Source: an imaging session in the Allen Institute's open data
# A creeping eye hands the same grating from cell to cell in mouse visual cortex

For 27 minutes this mouse sat almost motionless while one striped pattern flashed more than two thousand times. The screen repeated itself, but the visual cortex did not. In what is probably the input layer, one group of neurons answered the pattern for a while, fell quiet and was replaced by another. Every minute or few, the procession started again.

The cause appears to lie in the eye, which crept along with the stripes until a twitch of the body threw it back. The neurons were reporting faithfully a retinal image that kept shifting. Around this precise signal ran two much broader ones. The end of each grating pushed most of the recorded cells into a brief trough and rebound, and every twitch switched on the deep layers.

## The circuit and the experiment

Primary visual cortex (V1) receives input from the thalamus mainly in layer 4. Layers 2 and 3 above it pass signals to other areas, including the neighbouring lateromedial area (LM). Layer 5 below it sends output to the rest of the brain. Many layer 4 neurons are "simple cells", which respond only when light and dark stripes fall on the right parts of their receptive field, the patch of visual space they watch.

This session, from the Allen Institute's OpenScope project, followed 2,054 neurons for 73 minutes in a 16-week-old male. Four depths were imaged in V1 (63, 188, 272 and 378 µm) and four in LM (62, 174, 300 and 385 µm), each 9.5 times a second. The fast calcium indicator jGCaMP8s was concentrated in the cell bodies of excitatory and inhibitory neurons alike. Activity is given as percent change in fluorescence (ΔF/F). The V1 plane at 272 µm held the smallest cells, densely packed, and I take it to be layer 4. The deepest planes are probably upper layer 5.

The mouse was head-fixed on a wheel and had no task. In the oddball block, a full-screen drifting grating, the standard, appeared for 367 ms every 700 ms. It was shown 2,134 times. On 35 occasions each, it was turned by 45°, turned by 90°, held still or omitted. Before and after this block, 14 directions were shown in a random mix at the same pace. Later came a rapid sequence of gratings, the standard at irregular intervals, a replay of continuous grating motion, a noise movie shown twice, and small patches for mapping receptive fields.

The basic properties were ordinary: 84% of cells distinguished among grating directions, and 44% had a measurable receptive field. The behaviour was notable for its stillness. The mouse never ran. It only rocked the wheel in 42 fidgets, typically 3.5 s long, which filled 3% of the session.

## 1. Slow eye drift decides which cells answer

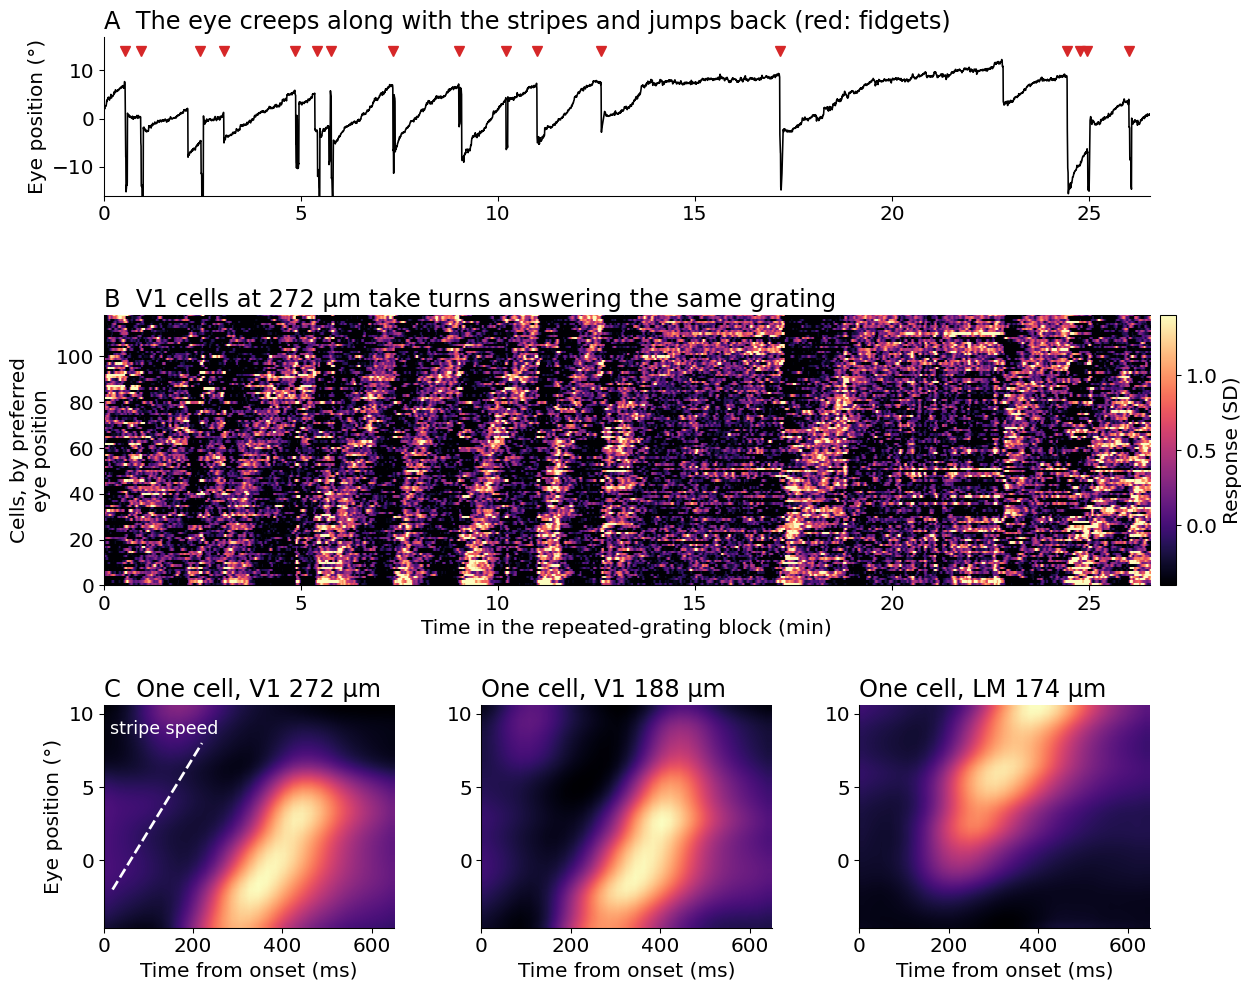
During the oddball block the eye traced a slow sawtooth (panel A). It crept horizontally at an average of about 5° per minute and covered a range of about 14°, more than half of the grating's 25° cycle. These angles are approximate, being scaled from the shift of receptive fields. Saccades, the quick jumps that reset the eye, came almost only with body movement. Across the session, 65 of 72 saccades fell within two seconds of a fidget.

Part of the creep looks like the optokinetic reflex, by which eyes follow a moving scene. In the random mix, a single flash nudged the eye by about 0.1°, and opposite gratings nudged it opposite ways. With one direction repeated, such nudges would add up. The eye drifted just as fast during the movie, however, so passive settling after saccades probably contributes.

Layer 4 followed the eye closely (panel B shows about a third of its cells, ordered by their preference in the first half of the block). Two short stretches of activity more than ten minutes apart were similar if the eye was in the same place, with a correlation of 0.55 across cells. Stretches less than two minutes apart correlated at 0.64 with the eye in the same place, but at only 0.10 if it had moved by 6–10°. A few degrees of gaze changed the response far more than ten minutes of repetition did. From a single flash, the cells of this plane gave away the eye's position with a median error of 1.0°, against 3.6° for a fixed guess.

The mechanism shows in the timing. Each flash began with the stripes in the same place on the screen and lasted less than one cycle. If the eye has moved downstream, a stripe must travel farther to reach a cell's receptive field. At a stripe speed of 50° per second, the response should come 20 ms later for each degree. Among 67 cells whose response peak could be followed through the flash, 61 shifted in the same direction, and the median delay was 15 ms per degree (panel C shows three clear cases). With enough displacement, the right stripe no longer arrives before the flash ends. That cell drops out and another takes over.

Such sliding cells were a minority. About three quarters of the gaze-dependent cells responded most as the grating appeared or vanished. Their timing moved by only 3–4 ms per degree, but their strength rose and fell with gaze, probably according to which stripe covered the receptive field at that instant.

Arousal or brain motion would not produce a sliding delay. The dependence also needed a stimulus. In the 49 most gaze-dependent cells it vanished late in blank trials, yet 92% of them showed the same preference when the standard returned in the irregular block. The movie gave a parallel result. Layer 4 cells repeated their responses with a mean correlation of 0.56 when gaze on the two showings lay within 3°, and 0.24 when it differed by more than 6°.

A 2026 preprint on marmoset V1 likewise traces most response variability to small eye movements. In this mouse, a turnover of cells that could pass for an unstable code was largely a change in what the retina saw.

## 2. Layer 4 is the most tied to the retina

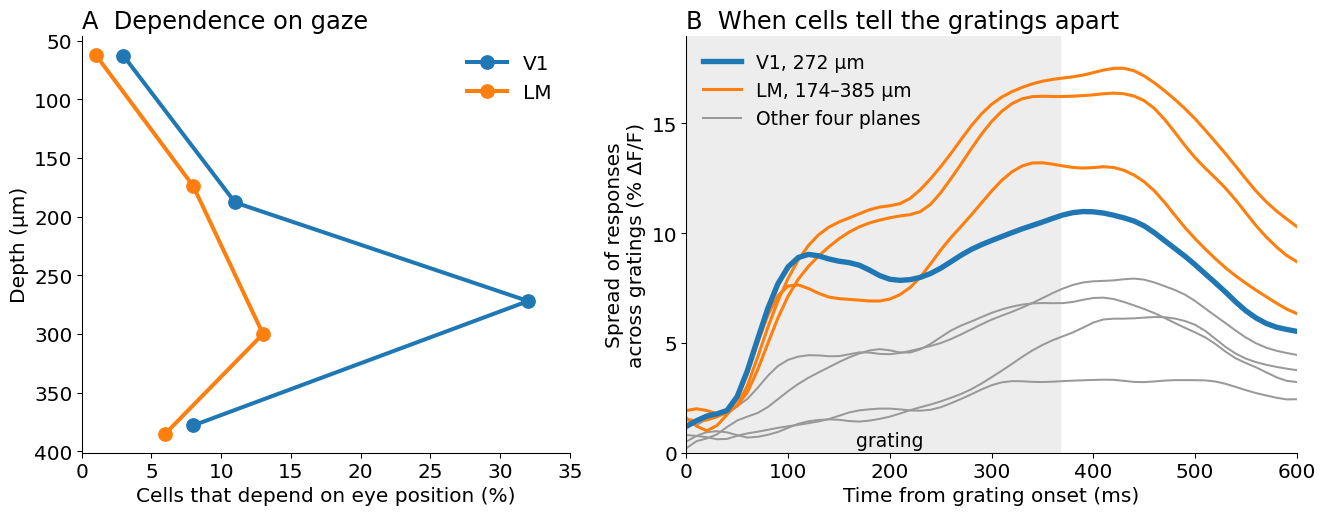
Gaze did not matter equally everywhere. I count a cell as gaze-dependent if eye position predicted more than 3% of its flash-to-flash variance, beyond what elapsed time, pupil size and time since the last fidget predicted. Chance gives 0.1% of cells. In V1 layer 4, 32% qualified. The other V1 planes had 3–11%, and the LM planes 1–13% (panel A).

This was not simply because layer 4 had more cells tuned to the standard. Among cells that favoured it, 46% were gaze-dependent in layer 4, against 14% elsewhere in V1 and 13% in LM. The deepest LM plane was especially steady. A 6–10° shift of gaze lowered the similarity of its activity patterns only from 0.66 to 0.51. But LM was not immune. At 300 µm the same shift lowered similarity from 0.57 to 0.22, and each of the three lower LM planes gave away the eye's position with a median error of 1.1–1.3°.

Layer 4 had no clear head start over LM (panel B). By 110 ms after onset, its cells' responses varied from grating to grating by about 9% ΔF/F, already four fifths of the eventual peak. The three lower LM planes had reached 8–9% by the same moment. They then roughly doubled in a second wave, which peaked at 350–430 ms. The rest of V1 started more weakly, at 1–4%, and the top of LM carried little information about the grating for the first 200 ms.

The gradient in gaze dependence fits the classical account, in which thalamic input builds position-sensitive simple cells and later stages pool many of them. Pooling keeps a stripe's orientation while discarding its exact position. Here it would soften the effect of the animal's own wandering eye on later stages, without removing it. The recording shows the gradient but not the connections that produce it.

## 3. After a pause, a grating quiets more cells than it excites

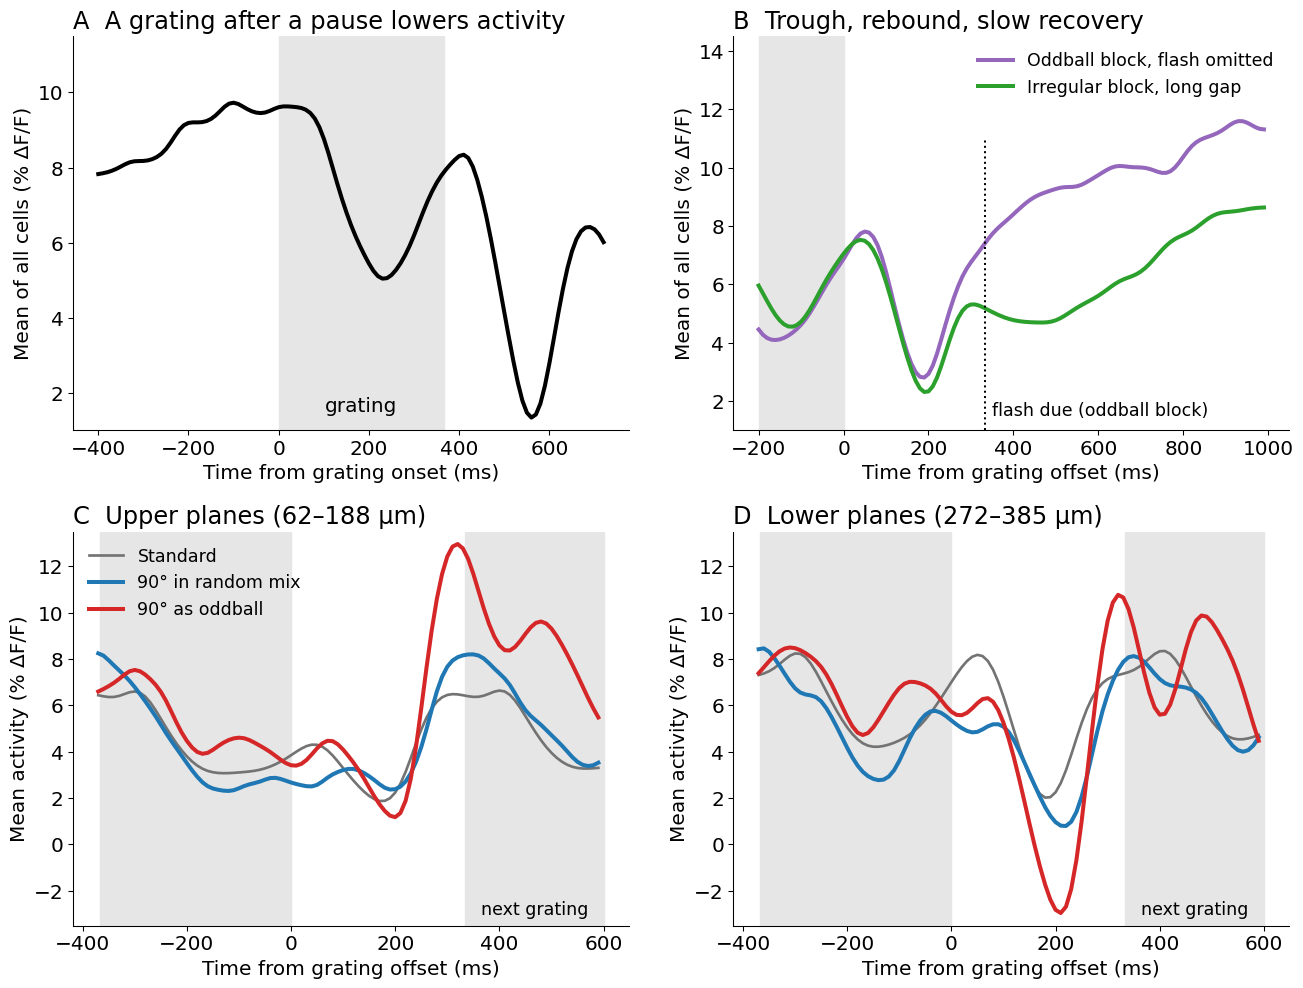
When the standard appeared after a pause of about a second or more, average activity fell (panel A). It dropped significantly in 54% of cells and rose in 15%. Roughly half or more of the cells were suppressed in every plane. Excitation was more selective, reaching 20–24% of cells in V1 layer 4 and the three lower LM planes, but only 3–8% elsewhere. Discounting the glow from surrounding tissue more severely left the imbalance standing, at 44% against 17%.

A pause is not a neutral baseline, however. Activity climbed during it to 8.6% ΔF/F, and the grating brought this down to 6.6%. Later, with only small, distant patches on the screen, activity sat lower still, at 4.7%. The grating may therefore partly be cutting short an after-response to the previous one.

Compared with those distant patches, a 20° patch over the recorded part of the visual field excited 37% of cells, suppressed 8% and raised the mean to 8.3% ΔF/F. That a small patch outdid the whole screen fits surround suppression, in which a large stimulus recruits inhibition from a wide stretch of cortex. But the patches came in a different block and had finer stripes and faster flicker, so size was not the only difference.

Large calcium events were sparse and brief. The median cell produced about seven a minute, and the middle 80% of cells produced between 1.6 and 17. A typical event peaked near 70% ΔF/F and was mostly over in 200 ms. The busiest tenth of cells supplied a quarter of all events. A typical grating flash contained a large event in 5.7% of cells, while an equally long blank contained one in 7.9%. Compared with a brief blank, a grating concentrated activity in a tuned minority and lowered it overall.

## 4. The end of each grating sets off a trough and a rebound

The deepest silence came after the grating had gone. All eight planes reached a trough 175–200 ms after the standard ended. They then rebounded to a peak at about 290–350 ms, with 82% of cells rising significantly. The trough was dependable: for gratings that followed a pause, activity fell below its earlier level on 97% of trials.

The next flash was due at 334 ms, so the rebound looks like anticipation. But it came at nearly the same delay in the irregular block, where the next flash could not be timed (panel B). The shorter, 267 ms gratings of the rapid sequence also left a trough 190 ms after they gave way to a blank, and a rebound at 335 ms. The timing is therefore set by the end of the stimulus. The rebound's size did differ, at 3.6% ΔF/F in the oddball block and 2.0% in the irregular one. Rhythm is unlikely to be the reason, because the standard's rebound was similarly small in the evenly paced random mix.

The rebound belonged mainly to the resting state. When the mouse was moving with a wide pupil, it shrank to 0.8%. Other work describes visually evoked 3–5 Hz oscillations in mouse V1 (Einstein and colleagues, 2017) and ties such rhythms to the loop between thalamus and cortex (Nestvogel and McCormick, 2022). My guess is that the trough and rebound are one cycle of that rhythm. Calcium signals cannot show whether the trough reflects local inhibition or a pause in thalamic drive.

## 5. An omission acts mostly like any other pause

When a standard was omitted, activity climbed for most of a second to about twice its usual level. This resembles a signal of surprise, but most of it needs no violated expectation. From the trough to about 850 ms after the last grating, activity rose by 7.2% ΔF/F during omissions. It rose by 4.8% during ordinary long gaps in the irregular block, and by 4.5% during blanks in the random mix.

Much the same cells were responsible. The pattern of rises across cells correlated at 0.78 between omissions and ordinary gaps, close to the 0.84 between two halves of the omission trials.

About two thirds of the climb thus occurs in any pause, either as a release from suppression or as a slow response to the grating's end. The remaining third was statistically reliable (p = 0.004 against ordinary gaps) and could reflect expectation. However, the two curves in panel B begin to part before the flash is due, and they come from different parts of the session. Faster recovery from a heavily repeated stimulus would also explain the excess.

## 6. The clearest oddball signal comes after the oddball has gone

While the gratings were on the screen, the effects of context were familiar and modest. Cells that favoured the standard gave 62% of the response they gave to the same grating in the random mix, or 58% with gaze matched. This adaptation did not deepen with time. Their response grew from 9.3% to 12.0% ΔF/F between the first and last thirds of the block, and it grew by a similar proportion from the first random mix to the second.

Cells favouring the 90° grating responded 1.28 times as strongly when it was an oddball as when it was part of the mix. The ratio was 1.15 with gaze matched, leaving only ten oddballs, and 1.11 against the second mix alone. Neither was distinguishable from one. The 45° oddball (0.97) and the stationary one (1.06) gained nothing clear.

A broader effect arrived about 300 ms after the 90° oddball ended, nearly 700 ms after it began (panels C and D). The lower planes first fell into an unusually deep trough. The upper planes then rebounded to 12.4% ΔF/F, against 7.7% after the same grating in the mix and 6.4% after a standard. The difference rests on 29 oddballs (p < 0.0001) and appeared before the next grating could have reached cortex. It was present in both areas, in both halves of the block and with gaze matched. The lower planes showed a smaller, less secure increase.

This burst was not confined to cells tuned to the oddball. Upper-layer cells with no preference for it gained 4.3% ΔF/F, and those that preferred it gained 7.8%. The pupil did not dilate, which argues against a general startle. Neither the 45° nor the stationary oddball produced a clear extra burst, so it does not mark every rare event.

Electrical recordings have placed deviance signals in layers 2 and 3, at 150–230 ms after onset (Gallimore, Ricci and Hamm, 2023). The burst here shares that location but comes much later. One possibility is that a perpendicular grating drives a wholly unadapted set of neurons, which provokes a larger rebound. The trough alone does not explain it, since deeper troughs were not followed by larger bursts. I chose this moment after seeing the burst, and it needs confirming in other animals.

## 7. Fidgets switch on the deep layers

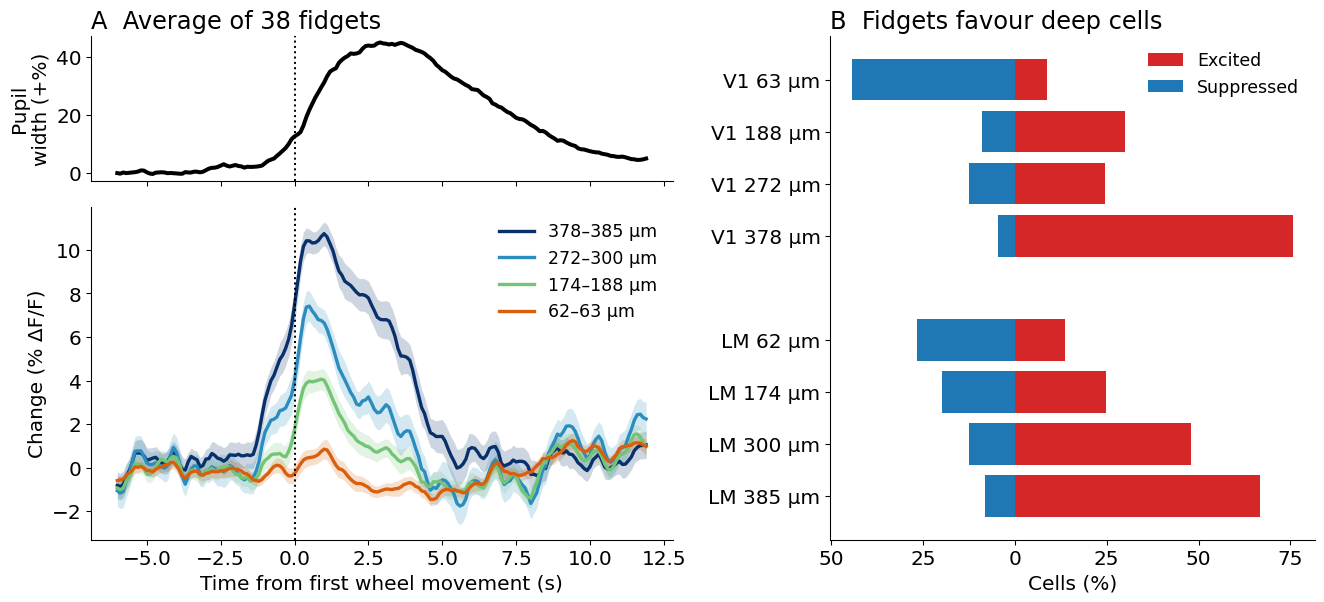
Each fidget was a burst of arousal, with the pupil widening by 45% over about three seconds. The cortical response depended steeply on depth. From top to bottom in V1, fidgets excited 9%, 30%, 25% and 76% of cells. In LM they excited 14%, 25%, 48% and 67%. The top planes leaned the other way, with 44% of V1 cells and 27% of LM cells suppressed. The deepest planes outdid the shallowest in all 38 well-separated fidgets.

Deep cells began to rise about a second before the wheel measurably moved. They reached half their peak 0.3 s before it moved, roughly a second before the pupil did the same. They may have been responding to smaller postural movements that the wheel missed.

Movement of the tissue is an unlikely explanation. The gradient appeared in inferred firing events and survived stricter removal of background glow. It also had a counterpart during stillness, when cells excited by fidgets tended to follow small fluctuations of the pupil (a correlation of 0.55 across cells). The suppression near the surface is less certain, because widening blood vessels can dim the cells beneath them.

A large survey of excitatory neurons found fidget responses to be alike across layers (Ramadan and colleagues, 2022). This mouse differs, perhaps because its labelling includes inhibitory cells, or because these fidgets were defined by the wheel and not by video. Acetylcholine is a candidate cause: a 2024 study in eLife found that cholinergic input to visual cortex signals movement and enhances the responsiveness of layer 5. It was not measured here.

## What this cortex was doing

Three influences stood out at different depths. Layer 4 of V1 most closely tracked where the stripes lay on the retina. The upper layers showed their broadest sensitivity to context in the rebound after a grating. The deep layers rose with each fidget, slightly ahead of the wheel. Fidgets linked the first and the last, because the same twitch that roused the deep cells also reset the eye and so changed which input cells would answer next.

All of this comes from one very still mouse, and a running animal would probably show less drift and weaker rebounds. The eye effect nevertheless bears on any experiment that repeats a stimulus. Layer 4's response to the standard resembled its response to the same grating in the random mix with a correlation of 0.80 when gaze was alike, and only 0.42 when the eye had crept farthest. A difference of that size could easily be credited to expectation.

